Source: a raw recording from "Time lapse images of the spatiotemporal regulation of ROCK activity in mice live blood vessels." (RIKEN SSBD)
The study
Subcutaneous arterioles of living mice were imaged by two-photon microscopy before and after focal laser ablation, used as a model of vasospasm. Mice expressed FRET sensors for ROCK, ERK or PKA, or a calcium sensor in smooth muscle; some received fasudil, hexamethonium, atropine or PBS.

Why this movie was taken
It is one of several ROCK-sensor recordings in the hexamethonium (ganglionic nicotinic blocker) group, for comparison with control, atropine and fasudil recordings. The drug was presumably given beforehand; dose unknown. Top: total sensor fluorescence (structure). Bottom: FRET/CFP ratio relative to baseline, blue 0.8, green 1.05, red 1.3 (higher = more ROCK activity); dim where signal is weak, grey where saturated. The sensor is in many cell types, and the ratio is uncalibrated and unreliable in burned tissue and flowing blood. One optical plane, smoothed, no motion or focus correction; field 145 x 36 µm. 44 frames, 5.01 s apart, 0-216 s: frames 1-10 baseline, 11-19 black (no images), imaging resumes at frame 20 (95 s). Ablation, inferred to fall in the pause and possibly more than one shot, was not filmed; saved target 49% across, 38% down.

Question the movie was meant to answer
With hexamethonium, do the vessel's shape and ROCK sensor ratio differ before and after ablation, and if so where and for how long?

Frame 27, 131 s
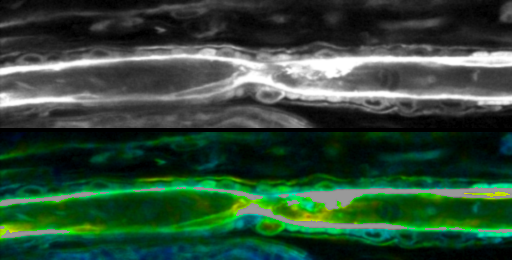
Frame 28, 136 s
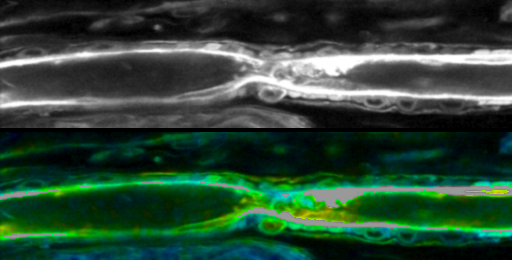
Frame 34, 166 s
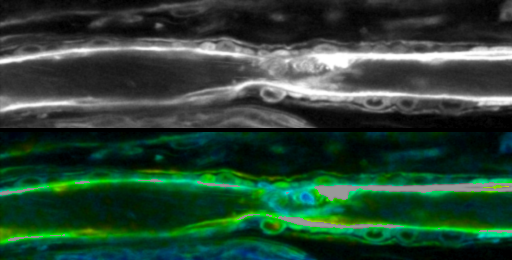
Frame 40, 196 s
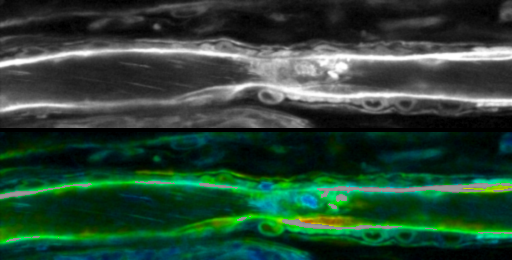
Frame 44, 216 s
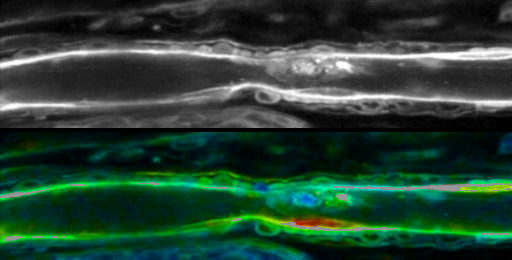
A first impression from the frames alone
One lining cell facing the plug gains sensor ratio in two phases while the vessel is already reopening. Seen: from 131 s a lens-shaped body on the lower lining has a raised ratio (notes: about 1.15, against 1.04-1.07 for an oval there at baseline). It dips at 166-176 s while hazy material spreads beside it, then climbs to about 1.23 in the last image. At 216 s it is mostly unsaturated and sharply outlined, and it has the strongest coherent signal in the field. The second rise follows growth of the plug, and no comparable rise appears in the lining of the far right segment. Known: thrombin activates RhoA/ROCK in cultured endothelium. Inference: products of the plug, or fast shear in the narrow gap, may activate ROCK in the endothelium facing them, which could open junctions or extend local thrombosis. An injury artefact, or a different cell drifting into the plane, is also possible.

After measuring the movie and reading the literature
Vessel-lining cell opposite injury plug gains sensor signal
After a laser injury, one body in the vessel lining that faces the plug (1 of 1 followed) had a ROCK-sensor ratio about 15% higher than before, while the rest of that vessel's lining changed less; the reported two-step timing, the enzyme responsible and the cause are not shown, and no other movie gave an equally local rise.

The tests that would settle cause could not be run: no z-stack, raw channels, dead sensor, or thrombin or platelet block. Those that could be run and came out against the reading are these. Decoding showed no clear donor loss. An oval far from the plug also rose, from 1.05-1.08 to 1.12-1.14 late. No other movie of five showed an equally local rise.

What remains is one cell. The inner lining of a small artery is a single sheet of endothelial cells, and a lens-shaped body in that lining lies across the lumen from the laser-made plug. Its ratio was 1.05-1.08 in ten baseline frames, 1.17-1.20 in frames 37-43 and 1.23-1.24 in the last, at baseline brightness. Along the field, only the three bins at this body rose by more than 0.08, with a median of 0.01 elsewhere. Pixels near saturation carry no bias elsewhere, and the fixed baseline scaling cannot create it. Smoothing and a single plane remain concerns: the best match of the body after injury is shifted 7-13 pixels and imperfect, while neighbouring muscle rings shifted 4-6. It is probably the same cell, not certainly.

The two phases are not shown. At 120-150 s the signal is a band extending into the lumen and the body is not resolved. The dip falls exactly when haze brightens the area; haze explains a good part of it, but perhaps not all.

Control 4b rose more, to 1.24-1.28 on its lining, but in 19 of 25 bins, and its upper lining was already drifting upward before injury. It is loose support. Two hexamethonium vessels and the fasudil vessel showed no rise in any bin, so the fasudil result cannot be credited to ROCK inhibition. The atropine movie is scattered and partly debris.

The likeliest account is a genuine sensor change in a surviving lining cell, evoked by injury or the plug, above a smaller general rise. Thrombin, shear, junction opening, spreading thrombosis and ROCK itself are untested; a depth change, injury chemistry or another kinase could do it. The nearest work I opened shows RhoA rising in cultured endothelium within 3-5 minutes of histamine or thrombin (PMC6125323). What would be new is only the setting, one lining cell in a living arteriole. The source paper was not found and the record is silent, so this is 'not found in print' in a limited search, and modest in interest.

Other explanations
1) Plane or cell change (0.25). FOR: the lens fit is shifted 7-13 px and imperfect; ovals in this lining have higher ratios than their surroundings even at baseline; the last jump comes as the wall moves ~1 px. AGAINST: outline and brightness return, and the baseline 99th percentile near the plug was only 1.09. A z-stack is needed.
2) Injury chemistry (pH, donor damage, autofluorescence) (0.15). FOR: close to the lesion, no clear donor loss. AGAINST: plug material has low ratio (0.94-0.96).
3) Another kinase acting on the sensor: compatible with a genuine change and untested. PMC11548655 states that no earlier ROCK biosensor avoided crosstalk.
4) Plug haze over the cell: may explain the early signal and much of the dip; cannot give the late rise, since late haze is ~1.0.
5) Fast shear in the gap: flow streaks are present from 156 s, but speed was not measured. The 4b neck showed no dark lumen in this plane, which does not prove closure.
6) Thrombin: plausible timing, untested.

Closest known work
Nearest: PMC6125323 (opened, passages): RhoA FRET rises in cultured human microvascular endothelium 3 min after histamine and 5 min after thrombin; ROCK-inhibitor results read there are for histamine/thrombin barrier loss. Same pathway, cell type and minutes; differs in RhoA rather than ROCK, culture, no laser plug. Left as new: one lining cell in a live arteriole, cause unproven.
PMC4857094 (opened, passages): RhoA/B/C FRET sensors respond to thrombin in cultured endothelium; culture only.
PMC7383902 (opened, passages): review describing ERK and PKA FRET in platelets during thrombus formation in mice (Hiratsuka 2017, not opened); other kinases, platelets not lining.
PMC11548655 (opened, passages): ROCK sensor in fibroblasts.
PMC6288100, PMC10717653 (abstracts only): shear and RhoGDI-alpha in HeLa cells; thrombin and ROCK-dependent myosin phosphorylation in cultured endothelium.

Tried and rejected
Rejected: saturation-rim bias (flat with distance); brightness dependence (r -0.05, -0.23); global ratio drift in this movie (median bin +0.01).
Not rejected: plane change (0.88-0.94 match, shift 7-13 px); haze mixing as only part of the dip.
Came out against: donor loss; far oval unchanged (it rose); local repeat in other movies (0 of 5).
Withdrawn from my first draft: 'same position', 'upper-right oval did not rise', and 4b as a clear, local repeat.
Could not be run: raw donor/acceptor channels, z-stack, dead sensor, thrombin or platelet block. Processing: frames are smoothed, contrast-fixed renderings of one plane, with the ratio decoded from hue and clipped at 1.3; smoothing can mix neighbours, and baseline scaling is constant within a movie so cannot create the rise. 191212_4a and 200129_10f were not opened (limit of five).

